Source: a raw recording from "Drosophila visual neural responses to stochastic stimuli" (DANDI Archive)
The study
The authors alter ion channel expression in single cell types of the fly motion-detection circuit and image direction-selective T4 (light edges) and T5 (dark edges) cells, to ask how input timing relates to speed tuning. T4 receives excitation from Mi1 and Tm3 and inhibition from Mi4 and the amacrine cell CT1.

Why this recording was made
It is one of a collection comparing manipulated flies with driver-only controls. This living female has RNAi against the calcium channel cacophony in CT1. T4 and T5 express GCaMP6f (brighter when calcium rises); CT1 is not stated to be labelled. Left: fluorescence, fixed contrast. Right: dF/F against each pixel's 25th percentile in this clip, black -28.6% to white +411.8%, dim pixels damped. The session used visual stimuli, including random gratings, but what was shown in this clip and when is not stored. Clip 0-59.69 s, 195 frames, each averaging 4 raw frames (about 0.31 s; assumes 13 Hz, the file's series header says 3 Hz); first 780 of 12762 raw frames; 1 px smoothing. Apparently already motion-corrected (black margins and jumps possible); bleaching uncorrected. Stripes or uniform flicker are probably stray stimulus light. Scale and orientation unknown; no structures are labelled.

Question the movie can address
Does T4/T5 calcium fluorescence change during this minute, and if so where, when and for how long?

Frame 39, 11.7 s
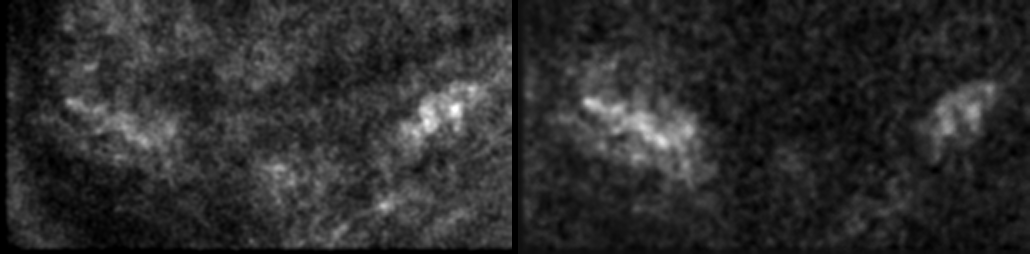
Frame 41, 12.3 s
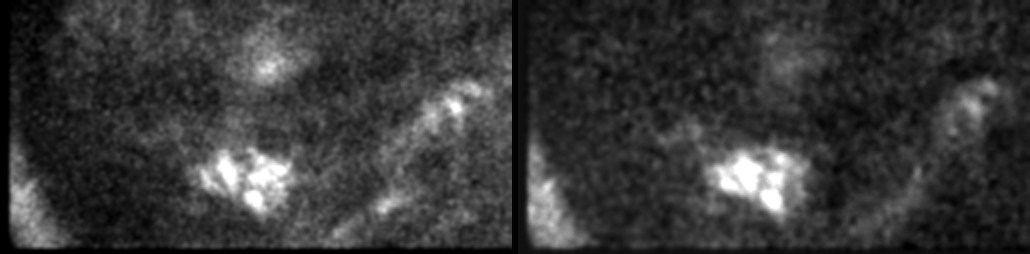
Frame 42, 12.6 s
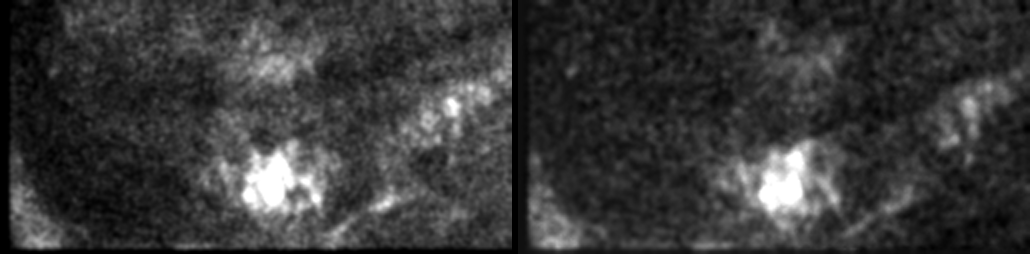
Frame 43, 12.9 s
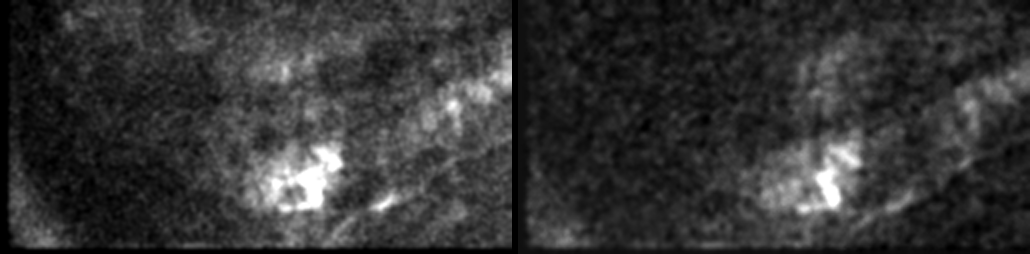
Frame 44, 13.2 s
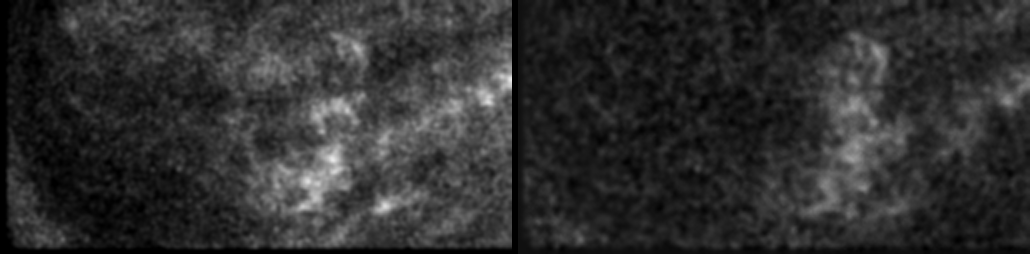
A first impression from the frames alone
Adjacent layers swap dominance when the activity front reverses direction. Seen: inward fronts (11.4-13.2, 23.4-25.2 s) are strongest in the lower layer; outward fronts (33.5-35.4, 45.5-47.7 s) are strongest in the row. The notes give the lower layer about 310% and 163% inward against 114% and 70% outward, and the row about 92% and 55% against 302% and 187%. Established: T4/T5 terminals sort into lobula plate layers by preferred direction. Inference: these are neighbouring layers with opposite preferences, so direction selectivity is still present despite the CT1 manipulation. The weaker layer is not silent, which makes its null-direction response worth comparing with controls.

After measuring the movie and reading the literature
Neighbouring fly motion bands prefer opposite directions
In one of three flies labelled as having a calcium channel knocked down in the CT1 neuron, and in one control fly, two neighbouring bands of motion-sensing nerve endings each responded most to one of two opposite directions of sweeping activity, a pattern already known from normal flies.

What counts against a wide claim comes first. The same test passes in only 1 of 4 other usable movies, and in 1 of 3 flies labelled CT1 cacophony RNAi, this one included. Stimulus direction, layer identity and knockdown efficacy cannot be tested here.

T4 and T5 neurons report local motion and their terminals sort into lobula plate layers by preferred direction. The first reader saw two neighbouring bands swap dominance when the activity front reversed.

In this movie that is real in 4 of 4 events. The lower band peaks at 253% and 176% in events 1-2 and 99% and 48% in events 3-4; the row at 60% and 46%, then 185% and 163%, against quiet SDs of 6-7%. Fronts run left to right in the first pair and right to left in the second. Bands defined from events 1 and 3 keep their preference in events 2 and 4, in all four position bins. The two direction maps correlate at 0.90, shifted maps reaching at most 0.49.

Processing is an unlikely cause. The result holds in raw fluorescence and without my extra smoothing (0.90, 0.86), with background light removed, and with image shifts of at most 0.4 px. Four-frame averaging and the 1 px smoothing in the file cannot be undone; they blur time and mix neighbours, which would weaken a swap rather than make one. The one-minute excerpt holds a single order of directions, so adaptation is not fully excluded.

Background light rises across events 1 and 3 and falls across 2 and 4. The likely sequence is bright edge, dark edge, then both reversed; this is inference. In this fly direction maps repeat better (0.92) than polarity maps (0.49), so direction is the main axis, with a polarity or amplitude difference on top. In three other flies polarity repeats better than direction. Some activity does not fit one travelling front: part of the lower band lights early in event 3, and a right-hand segment starts early in event 1.

The interpretation is partly supported. Direction-dependent, band-sorted responses are seen in this fly and in one CT1-driver control (r=0.84, null 0.40). 'Neighbouring lobula plate layers' is a strong inference. 'Despite the CT1 manipulation' rests on the label alone. Weaker-to-stronger ratios (0.24-0.32 here) overlap other flies (0.23-0.50), giving no sign of a changed null response.

Adjacent opposite layers are textbook knowledge (PMC5582866; PMC7069908), and moving edges are routinely used to define T4/T5 terminals. The source paper was unreadable; its abstract presupposes directional signals. The finding is real in this movie and ordinary.

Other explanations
1. ON/OFF sorting instead of direction: in this fly the direction maps repeat better (0.92) than the polarity maps (0.49), and the winner follows direction across one light and one dark step each way. About 3% as the main cause. A polarity/amplitude difference does exist on top, and it repeats better than direction in 3 of 4 other usable movies.
2. Retinotopy (bands see different places): both bands carry fronts over the same x-range in both directions. About 2%.
3. Order or adaptation: only one order (same direction twice, then the reverse) is present. The row's roughly threefold rise argues against fatigue, but no later reversal exists to test it. About 3%.
4. Motion, focus, stray light or processing: shifts at most 0.4 px; result survives background subtraction, raw fluorescence and no extra smoothing. About 1%.
5. Null-direction response enlarged by CT1 knockdown: weaker/stronger ratio 0.32 light and 0.24 dark here; other CacRNAi flies 0.44 and 0.41, and 0.26 and 0.41; CT1 control 0.50 and 0.23; Mi1 control 0.30 and 0.41. Overlapping, one CT1 control, mixed planes: no evidence for it.

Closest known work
Nearest: PMC5582866 (opened) states that T4/T5 project by preferred direction to four layers (1 front-to-back, 2 back-to-front, 3 up, 4 down, citing Maisak 2013). Same: neighbouring layers, opposite preferences, ON and OFF cells alike. Differs: unmanipulated flies, single-cell receptive fields.
PMC7069908 (opened): review, adjacent layers represent opposite directions.
PMC8769539 (opened): GCaMP6f in T4/T5 terminals, ON and OFF edges in eight directions, layers A-D; unmanipulated flies, 14 flies.
PMC5047565 (opened): gratings activate direction-specific sublayers; GCaMP5.
PMC13211874 (opened): moving edges in four directions used to define T4/T5 terminals; blocking C2/C3 raises null-direction responses. Closest perturbation; not CT1.
PMC8371135 (opened): CT1 input to T5; no layer map under CT1 knockdown in the passages read.
Left as new: only an example in a fly labelled CT1 CacRNAi, one of three.

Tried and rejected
The first bad-frame filter wrongly flagged most dim frames; its numbers are discarded and a structure-correlation filter replaced it. The map without background subtraction agreed in the main movie but was contaminated by stray light and shifted frames in others. I had written that polarity sorting was excluded and that one other knockdown fly was borderline; a check showed an added polarity/amplitude component and put that fly below the null in a second version, so both claims are narrowed. A knockdown-versus-control comparison was not pursued: one CT1 control, different planes, no layer labels. 'Inward' and 'outward' are replaced by left-to-right and right-to-left.

